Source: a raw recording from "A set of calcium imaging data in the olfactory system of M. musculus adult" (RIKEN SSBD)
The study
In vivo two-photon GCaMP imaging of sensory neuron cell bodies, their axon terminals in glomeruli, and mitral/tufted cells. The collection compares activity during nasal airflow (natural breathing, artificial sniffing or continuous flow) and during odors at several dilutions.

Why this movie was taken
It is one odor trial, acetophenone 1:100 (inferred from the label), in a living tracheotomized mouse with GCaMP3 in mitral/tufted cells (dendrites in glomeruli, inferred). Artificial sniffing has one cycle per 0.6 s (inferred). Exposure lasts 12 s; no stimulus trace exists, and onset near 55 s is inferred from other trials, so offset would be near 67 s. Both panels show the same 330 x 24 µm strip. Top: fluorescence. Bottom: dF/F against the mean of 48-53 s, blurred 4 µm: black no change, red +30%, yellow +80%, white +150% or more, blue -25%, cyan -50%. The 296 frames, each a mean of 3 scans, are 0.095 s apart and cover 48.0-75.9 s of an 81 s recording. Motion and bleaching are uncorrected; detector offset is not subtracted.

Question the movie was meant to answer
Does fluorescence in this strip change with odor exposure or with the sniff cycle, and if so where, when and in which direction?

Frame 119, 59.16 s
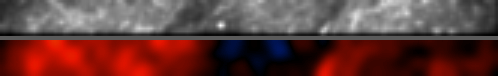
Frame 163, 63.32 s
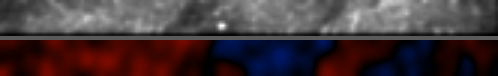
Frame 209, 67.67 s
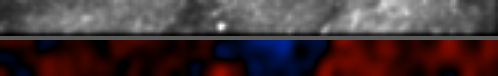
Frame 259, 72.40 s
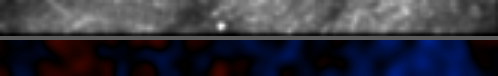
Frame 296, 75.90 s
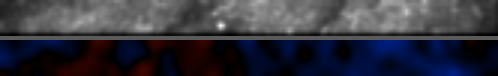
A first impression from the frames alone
The middle territory's clearest dip follows odor offset, then ends within one sniff. Seen: after the far response collapses near 68 s, the middle stays 4-7% below its mean for about 3 s (broadly low at 68.71, 69.47 and 71.08 s), then peaks about 10% above the mean at 71.45 s. The notes report the dip in three other trials. Inference: a slow inhibitory after-effect or a temporary loss of sensory input that ends abruptly. The spread of excitation may have masked the same suppression during odor, so offset may reveal it rather than start it.

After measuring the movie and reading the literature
After an odor ends, a glomerulus briefly dims
In four of four recordings of one spot in a mouse olfactory bulb, a weakly excited patch of output dendrites dimmed by about 7% for roughly 3 to 5 seconds after the presumed end of an odor, but its response to each sniff had already weakened during the odor, and the sudden recovery seen in one recording did not repeat.

What fails comes first. The sudden ending within one sniff is seen in 1 of 4 movies; the others recover over 1.9 to 4.4 s. A clean start at odor offset is seen in 2 of 4: in this movie and in 21 the middle was already below its baseline range at 64-66 s. Offset itself is inferred, from the collapse of the right territory. No blank, other odor, other animal or reference dye was available.

What stands is the dip. Mitral and tufted cell dendrites follow every artificial sniff without odor, and acetophenone excites the left and right territories strongly and the middle only briefly. After presumed offset the middle falls to -5.6, -9.5, -6.8 and -5.6% of its pre-odor level in 4 of 4 trials, while baseline windows of the same length span -3.2 to +3.2%. It survives a change of region, baseline window or assumed offset and is present in the separately drawn dF/F panel.

A second measurement changes its meaning. Sniff-locked modulation in the middle is lower in the dip than before odor in 4 of 4, but it had mostly fallen by late odor: -1.7 points then, -2.3 in the dip, with full or nearly full return after 73 s. Offset therefore exposes a weakening that was largely in place, and adds a little. The right territory falls only to baseline, though its modulation dips below baseline in 4 of 4; the left remains above baseline in every trial, weakly in 21. I infer suppression or adaptation built up during odor and unmasked when excitation ends. Receptor input, bulbar inhibition and intrinsic adaptation are not separated.

Could the data handling make it? The movie is a single plane, so no projection is involved. Averaging three scans attenuates sniff peaks equally throughout and cannot create a timed dip. The excerpt begins at 48 s, so the baseline is only 7 s long, and slow fluctuations before it are unseen. The strip is 24 um high and motion is uncorrected. Lateral shift is too small, but axial focus is untested; fine structure changes somewhat during late odor and the dip, and the bright spot and left edge also darken at offset. Focus and blood absorption remain possible, together about one in five.

Post-odor suppression of M/T glomeruli, with acetophenone among the odors, is reported in PMC13066794. What is left as new is narrow: one weakly excited patch in one field, four trials, with sniff modulation lowered from late odor until a few seconds after it. The source paper could not be opened and may plot these traces.

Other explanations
1. A separate after-effect that starts at offset (inhibitory rebound, afterhyperpolarization or loss of input): about 25%. For: dip begins at offset in 22 and 25. Against: decline begins earlier in 24 and 21; most of the modulation loss precedes offset.
2. Axial focus shift or tissue swelling: about 13%. Lateral drift is at most 0.75 display px (0.17 um) and a 1 px shift alters the middle by at most 0.65%. Against me: fine-structure correlation with baseline is lower (0.87-0.93 versus 0.98-0.995 within baseline) and relative fine contrast is below baseline in 21, 22 and slightly in 25, though higher in 24. Contrast was already low before offset in 21 and 22. A uniform dimming of 7% predicts a 7% modulation loss (about 11% with the largest offset tried), observed 16-35%; but the loss predates the dip, so this is weaker evidence than I first claimed, and a focus change need not be uniform.
3. Blood absorption: about 9%. Left territory stays above baseline in 4/4, weakly in 21; local absorption not excluded.
4. Bleaching or chance: about 3% for the dip (it recovers; 4/4). Chance is likely for the one-sniff ending.
The bright spot failed as a reference: it also falls at offset in 4/4 (3-10 points), with inconsistent recovery. It lies beside responding tissue, so this neither supports nor refutes an artefact, but it counts against a clean exclusion. Left edge also falls at offset in 4/4; left gap stays +2 to +5%.

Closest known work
PMC13066794 (opened; iScience 2026) is nearest: two-photon GCaMP6f of M/T glomerular dendrites, acetophenone among the odors; odor-excited glomeruli are suppressed after offset, and ON and OFF patterns are anticorrelated for seconds. Same: post-odor suppression of M/T glomerular signal. Differs: 5 s odor and population vectors. Left as new: only that a weakly excited patch under presumed artificial sniffing shows lowered sniff modulation from late odor through the dip; not found in the passages read.
PMC8059884 (passages): suppressed M/T calcium nearly always accompanies suppressed glutamate input; during odor.
PMC3578271 (passages): INHIBITED juxtaglomerular cells recover rapidly at offset, opposite timing.
PMC13116878 (passages): airflow drives part of basal glomerular activity.
PMC4585128 (abstract only): habituation after 30 s odor reflects reduced peripheral input. PMC5719977 (abstract only): mitral cells adapt to continuous odor.

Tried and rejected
One-sniff ending as a repeatable feature (1 of 4). Sniff-modulation loss as an offset event: rejected, most of it precedes offset. 'Matching trough' on the right: withdrawn, the right only returns to baseline. Lateral motion, saturation, repeated frames and display gamma: rejected. Bright spot as a reference: unusable. Stable fine dip pattern: not found, correlations between trials 0.02-0.72.

